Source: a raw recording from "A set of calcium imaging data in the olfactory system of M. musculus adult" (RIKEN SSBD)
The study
In vivo two-photon GCaMP imaging at several stages of the adult mouse olfactory system, comparing activity during nasal airflow (natural breathing, artificial sniffing or continuous flow) and during odors at several dilutions.

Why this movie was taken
It is one of many recordings, most of them narrow strips scanned at about 28 Hz to follow single sniff cycles; it was not picked for its content and may be uneventful. Living tracheotomized mouse, olfactory bulb, GCaMP3 in mitral/tufted cells (dendrites in glomeruli, inferred). Odor guaiacol 1:1000 (inferred from the file label), 12 s exposure; artificial sniffing, one cycle per 0.6 s (inferred). Stimulus times are not recorded; onset at about 55 s is inferred from other sampled trials of the series. Both panels show the same 187 x 32 µm strip. Top: gray fluorescence, lightly smoothed. Bottom: dF/F against the 48-53 s mean, 4 µm blur: black no change, red +30%, yellow +80%, white +150% or more, blue -25%, cyan -50%. 278 frames, 0.101 s apart (each the mean of 3 scans), 48.0-75.9 s of an 81 s recording. No motion or bleaching correction; detector offset not subtracted.

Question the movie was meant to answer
Does fluorescence in this strip change around the odor exposure or with the sniff cycle, and if so when, where and in which direction?

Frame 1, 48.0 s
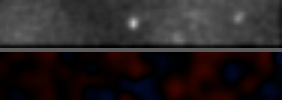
The strip most likely crosses the glomerular layer of the olfactory bulb, where mitral and tufted cells spread their apical dendritic tufts. In the bulb generally, sensory axons carrying the same odorant receptor converge on a glomerulus and release glutamate onto these tufts, while periglomerular and granule cells inhibit them. Calcium entering through glutamate receptors and voltage-gated channels brightens GCaMP3, so a rise reports excitation; a fall suggests suppression of ongoing activity. Because the mouse breathes through a tracheal tube, the artificial sniff alone sets nasal airflow. The experiment can therefore ask whether guaiacol, and each 0.6 s sniff, changes this activity. GCaMP3 decays slowly enough that sniff-locked ripples may be small and ride on a slower response.

The cells now appear to be at pre-odor baseline. Diffuse fluorescence on either side of a dimmer zone probably comes from dendritic neuropil of two glomeruli or parts of them, although no boundary is clear. The compact bright spots, the strongest lying in the dim zone and only several micrometres across, could be thick dendrites cut across or small cell bodies. Weak increases and decreases are scattered without following these structures, as expected from noise within the reference period; one frame cannot reveal sniff coupling.

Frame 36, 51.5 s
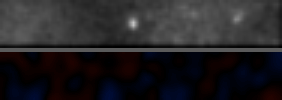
The mitral/tufted dendrites show no sustained calcium change before odor, but they already follow the artificial sniff faintly. The neuropil beyond the brightest spot brightens and dims by about 3-5% either way roughly every 0.6 s, with peaks near 48.6, 49.2, 49.7, 50.3 and 51.0 s. The weakly positive moments at 49.8 and 50.3 s are two successive pulses with a trough between them, not one lasting event. The opposite neuropil and the dim zone carry the same rhythm at about half that size.

Because the mouse breathes through its trachea, a 0.6 s rhythm points to nasal airflow. In other mouse recordings, receptor axons and mitral/tufted cells lock to sniffs without odor, partly, it is thought, because receptor neurons sense the moving air mechanically (PMC7378796). A tiny sniff-driven tissue movement could add to it, although the compact spots hold their places. Airflow alone produces no slow build-up; since this period supplies the reference, values near zero show stability, not silence.

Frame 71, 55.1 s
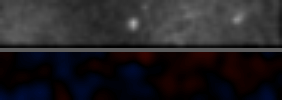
The mitral/tufted dendrites still show no odor-like calcium rise at 55.1 s, and their faint airflow rhythm simply continues. In the neuropil beyond the brightest spot, pulses of about 3-5% peak near 52.1, 52.8, 53.4, 53.8 and 54.6 s, with dips of similar size between them, so the present faint positivity is the start of another pulse.

The opposite neuropil follows at roughly half the size and, on average, about 0.1 s later. That delay, and the larger swings in one territory, fit sniff-driven input reaching different glomeruli with slightly different strength and timing better than spontaneous bursts, which need not keep a 0.6 s beat. A shared focus shift would move both territories together, so it is a poorer sole explanation.

The pulses neither grow nor accumulate: each sniff's small input is cleared before the next, leaving the dendrites at baseline as the inferred odor onset arrives.

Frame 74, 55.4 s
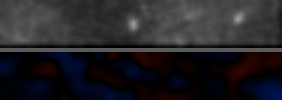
The mitral/tufted dendrites have not begun an odor response by 55.4 s; they complete one more airflow pulse. The neuropil beyond the brightest spot is about +3% at 55.2-55.3 s, the dim zone and opposite neuropil join at about +2% at 55.3 s, and all are back at reference by 55.4 s.

This lift arrives on the 0.6 s beat of the preceding sniffs and is no larger than they were, so it is probably the same airflow-driven input shared across the strip, the opposite side slightly later. Its quick return is ordinary for this rhythm, whose earlier pulses also fell within about 0.2-0.3 s, so it does not by itself demand tissue movement, though a slight movement could contribute. A delayed odor response is not excluded, because odor must still reach the receptors.

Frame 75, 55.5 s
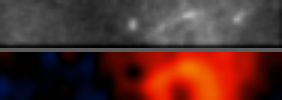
The dendritic tufts of one glomerulus have probably just been driven by the first effective odor sniff. Between 55.4 and 55.5 s, the neuropil beyond the brightest spot rises from around reference to roughly +30-60%, well above the earlier flicker, while the opposite neuropil stays near zero. Such a fast, shared rise fits synchronous receptor-axon input followed by a burst of mitral/tufted firing, with calcium entering many dendrites together. It comes about half a second after the inferred odor onset.

The strongest rise follows an arc of newly bright, elongated processes, probably thick tuft branches, around a patch that barely changes, perhaps a vessel or unlabelled cell bodies. The response also fades toward both sides, giving this glomerulus the boundary that was unclear at rest. The brightest spot scarcely changes, so it may not belong to the responding tufts.

Focus shift is less likely, because the compact spots hold their places and the other neuropil is unaffected. Whether the rise persists or follows each sniff remains open.

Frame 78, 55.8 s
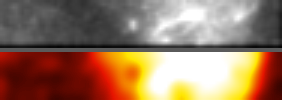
The odor-driven calcium rise in this glomerulus's mitral/tufted tufts more than doubles within 0.3 s, which makes it a clear excitatory response. The steepest step comes by 55.6 s, when most of the neuropil passes about +80%; much of it exceeds +150% by 55.7 s, and growth then appears slower, although the map saturates there. Firing probably continues through this half sniff cycle while calcium and GCaMP3 binding accumulate.

The thick branches brighten in place along with the finer neuropil, and the glomerulus keeps a sharp outer edge. Toward the dim zone the rise tapers, perhaps through sparse dendrites or out-of-focus light from the curved glomerulus. The brightest spot still hardly changes, so its local increase may come from surrounding neuropil.

The patch inside the arc now reaches about +80%, so my description of it as barely changing held only at first. The opposite neuropil gains roughly 10-15%, either weak activation or scattered light.

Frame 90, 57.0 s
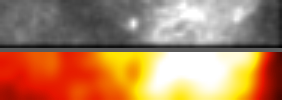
The responding glomerulus's mitral/tufted tufts now hold their calcium high while the opposite neuropil joins more slowly. In the first glomerulus, signal peaks near 55.8, 56.3 and 56.9 s and dips at 56.1 and 56.7 s. This keeps the roughly 0.6 s beat of the airflow ripple before odor at several times its size, so each odor-laden sniff probably triggers another firing burst before GCaMP3 has decayed.

The opposite neuropil holds at about +10-15% until 56.2 s. That first step may be mostly scattered light, because it comes with the first glomerulus's jump and tissue outside that glomerulus gains a similar 10-20%. The neuropil then climbs to about +25-30% by 56.7 s and +35% by 57.0 s. Scatter cannot explain this climb, which takes its clearest step while the first glomerulus dips, and the outer tissue stays near +10-20%. More likely, a second glomerulus with less sensitive receptors or stronger early inhibition is being recruited over successive sniffs.

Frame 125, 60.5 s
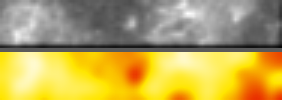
The two glomeruli cross: the second overtakes the first at about 58.6-58.9 s. Averaged over each sniff, mitral/tufted tufts of the first fall steadily from about +125% to +85%, while the second climbs to about +110% by 58.5 s and +115% by 60 s, its branched processes brightening in place. Odor-driven firing in the first probably weakens through receptor adaptation or growing inhibition by periglomerular cells; accumulating odor or release from early inhibition could delay the second.

Sniff pulses ride on both. The first swings by about 30-35% every 0.6 s (for example +68% at 60.2 s and +101% at 60.4 s), so its dendrites clear part of their calcium between bursts. The second, once high, swings by about 15%, peaking roughly 0.1 s before the first and falling as the first rises. A shared focus movement would not give opposite changes.

Tissue beyond the first glomerulus's outer edge also joins: a small focus climbs from about 57.5 s to near +80%, without a clear sniff rhythm, perhaps a third glomerulus or a dendrite. The dim zone rises too, then partly falls back near the brightest spot.

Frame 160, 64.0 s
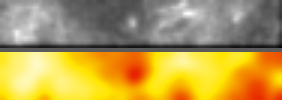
The mitral/tufted tufts of both glomeruli stay in a sustained odor response that is renewed at every sniff. The first keeps weakening slowly, its sniff average falling from about +85% to +68%, but it still pulses every 0.6 s: by 64 s it swings between about +48% and +85%. The average therefore falls without the pulses shrinking, as if each sniff still drives a full burst while the tonic calcium beneath it drains away, through adaptation or growing inhibition.

The second glomerulus holds near +110%, with a ripple of about 15-20% that peaks shortly before the first's. The two are thus driven at different moments of the sniff, probably reflecting different input latency or inhibition that follows the neighbour's burst.

The dim zone declines on the side of the brightest spot facing the second glomerulus, from about +60-70% to +50%. Because that glomerulus barely falls, bleaching is a poor sole explanation; adapting sparse dendrites or less out-of-focus light from the first fit better. The small focus beyond the first glomerulus persists near +70-75%. No odor offset is visible.

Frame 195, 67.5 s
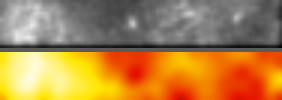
The second glomerulus's mitral/tufted tufts turn upward at the end of this interval, just as odor is expected to stop. Their sniff average sinks slowly from about +110% to +95%, while their pulses deepen to as much as 30% (about +83% to +113% near 67 s). Then, from about 67.2 s, they climb instead of merely completing another pulse, reaching +114% by 67.5 s. A 12 s exposure counted from the first glomerulus's response at 55.4-55.5 s would end at about 67.4 s, so odor offset, or the falling concentration around it, is the likely trigger.

The first glomerulus shows no sudden loss. Its sniff average declines evenly from about +68% to +53%, and every sniff still lifts its thick branches, peaks easing from about +85% to +70% and troughs from about +48% to +36%. Receptor adaptation or increasing inhibition fits this gradual weakening, and the opposed changes in the second glomerulus argue against bleaching or a shared focus shift.

The dim zone falls modestly and then lifts with the second glomerulus. The small focus beyond the first glomerulus stays near +70%, so it probably belongs to other cells.

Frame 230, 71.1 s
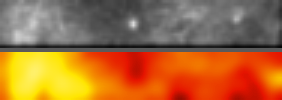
Both glomeruli rebound around the probable odor offset, the second first and the first more slowly. Mitral/tufted tufts of the second rise to about +124% by 68.1-68.2 s, and their sniff ripple shrinks to under a third of its size before offset, then returns as they decline to about +80% by 71.1 s. In three repeat trials the same rise also comes about 12 s after response onset, which ties it to the end of odor. As concentration falls, receptor neurons may recover from excessive drive, or inhibition may lift; in awake mice some mitral/tufted cells respond specifically to concentration decreases (PMC6397952). Calcium alone cannot separate these.

The first glomerulus keeps pulsing every 0.6 s throughout. Its peaks grow from about +70% at 67.6 s to +85% at 70.1 s and its troughs from +36% to +45%, before both begin to ease. This is a gradual gain of about 10% in the sniff average, not an abrupt gain and loss. Its drive is therefore partly recoverable, and residual odor probably still arrives with each sniff.

The focus beyond the first glomerulus stays near +70%, showing neither rebound.

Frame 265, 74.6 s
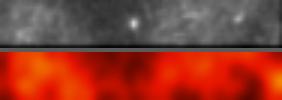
The second glomerulus's mitral/tufted tufts lose their excitation and fall below the first. Their sniff average drops from about +75% to +40%, fastest between about 72.4 and 73.8 s, and at about 73 s it crosses under that of the first, so the order reverses again. Each sniff still lifts them slightly, by some 10-15%, and their branched processes dim in place.

The first glomerulus weakens much less. Its pulses continue every 0.6 s, peaking near +78% at 71.3 s and +64% at 74.3 s, with troughs easing from about +42% to +29%; the low value at 74.6 s is one such trough. Losing half the second glomerulus's signal takes two to three seconds, far longer than the calcium needs to fall between sniffs in its neighbour, so firing there probably tapers over successive sniffs as residual odor clears.

The compact spots hold their positions, so a focus shift explains this poorly. Neither glomerulus has regained baseline some 7 s after the probable odor end. The dim zone sinks to about +25% and follows the second glomerulus, fitting sparse dendrites or out-of-focus light from it. The focus beyond the first falls only modestly, to about +50%.

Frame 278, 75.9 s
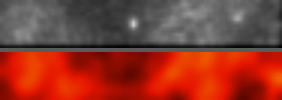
The first glomerulus's mitral/tufted tufts are still excited at every sniff, some 8 s after the probable odor end. They rise from about +29% at 74.6 s to +65% at 74.9 s, fall to +31% at 75.2 s, reach +57% at 75.5 s and fall again to +26% at 75.8 s; the thick branches swing more, from about +36% to +83%. This continues the 0.6 s rhythm already running, at about five to six times the size of the ripple that airflow alone produced, so each sniff probably still carries residual odor. A lasting gain in the circuit's response to airflow could look the same.

The second glomerulus, now near +25-45%, pulses too, by about 12-15% per sniff, and peaks slightly before the first. Its input is weaker but not tonic.

Each fall in the first takes only 0.2-0.3 s, so slight movement may add to it, but the compact spots stay in place and the two glomeruli peak at different moments, which a shared movement would not produce.

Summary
In the olfactory bulb, receptor axons excite mitral/tufted tufts within glomeruli while local interneurons limit them, and GCaMP3 reports the resulting dendritic calcium. From 48.0 to 55.4 s the tufts stayed at baseline but followed each 0.6 s sniff faintly, by about 3% either way in one glomerulus and half that across the dim zone. At 55.5 s the first glomerulus was abruptly excited, passing +150% across much of its neuropil by 55.7 s. A probable second glomerulus climbed from about 56.3 to 58.5 s, overtook the first near 58.6-58.9 s and held a sniff average of about +95-115%, while the first declined smoothly to about +53% by 67.5 s. From 67.2 s, about 12 s after the response began, the second rose again to +124% by 68.1 s; the first regained about 10% by 70 s. The second then fell faster and dropped below the first at about 73 s. Throughout, the first pulsed at every sniff by about 30-40%, and it was still doing so at 75.9 s. Sniff-by-sniff bursts of firing best explain this.

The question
Yes, to both parts. Around odor, fluorescence rises in both glomeruli, sharply in the first (55.4-55.8 s) and gradually in the second (56.3-58.5 s), with no sustained suppression below baseline. The strip at 55.4, 57.0, 60.5, 68.1 and 75.9 s shows this. Stimulus times were not recorded, but three repeat trials with guaiacol give the same sequence.

With the sniff cycle, fluorescence rises and falls every 0.60 s before, during and after odor. The ripple is strongest in the first glomerulus, about 6% from trough to peak with airflow alone and about 35% with odor, and about half as large in the second; the small outer focus shows no clear rhythm. Slight movement could contribute, but the two glomeruli peak at different moments and the compact spots stay within about half a micrometre, so shared movement is a poor explanation.

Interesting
First, odor changes the relative sniff timing of the two glomeruli. With airflow alone the second lags the first by about 0.1 s; during odor it leads by about 0.15-0.2 s and falls as the first rises. The repeats agree, so I am confident of the shift but not its cause, which could be receptor latency or inhibition from the neighbour. Imaging receptor-axon calcium in the same glomeruli and blocking GABA receptors would separate these.

Second, the second glomerulus rebounds at the probable odor offset, and its sniff ripple almost vanishes as it does. Receptors recovering as concentration falls, or inhibition lifting, could cause it. Its timing is firm across the trials; the mechanism is open. Recording odor with a photoionization detector and varying exposure length and concentration would test it.

Third, excitation persists some 8 s after the probable offset, with full sniff pulses in the first glomerulus. Lingering odor is the simplest explanation, prolonged circuit gain another; pausing the sniff after offset, then restarting it with clean air, would help tell them apart. The small focus beyond the first glomerulus, which appears by 58.2 s and stays near +70% to about 70 s, may be a third glomerulus or a separate dendrite; a wider field with a z-stack would settle it.

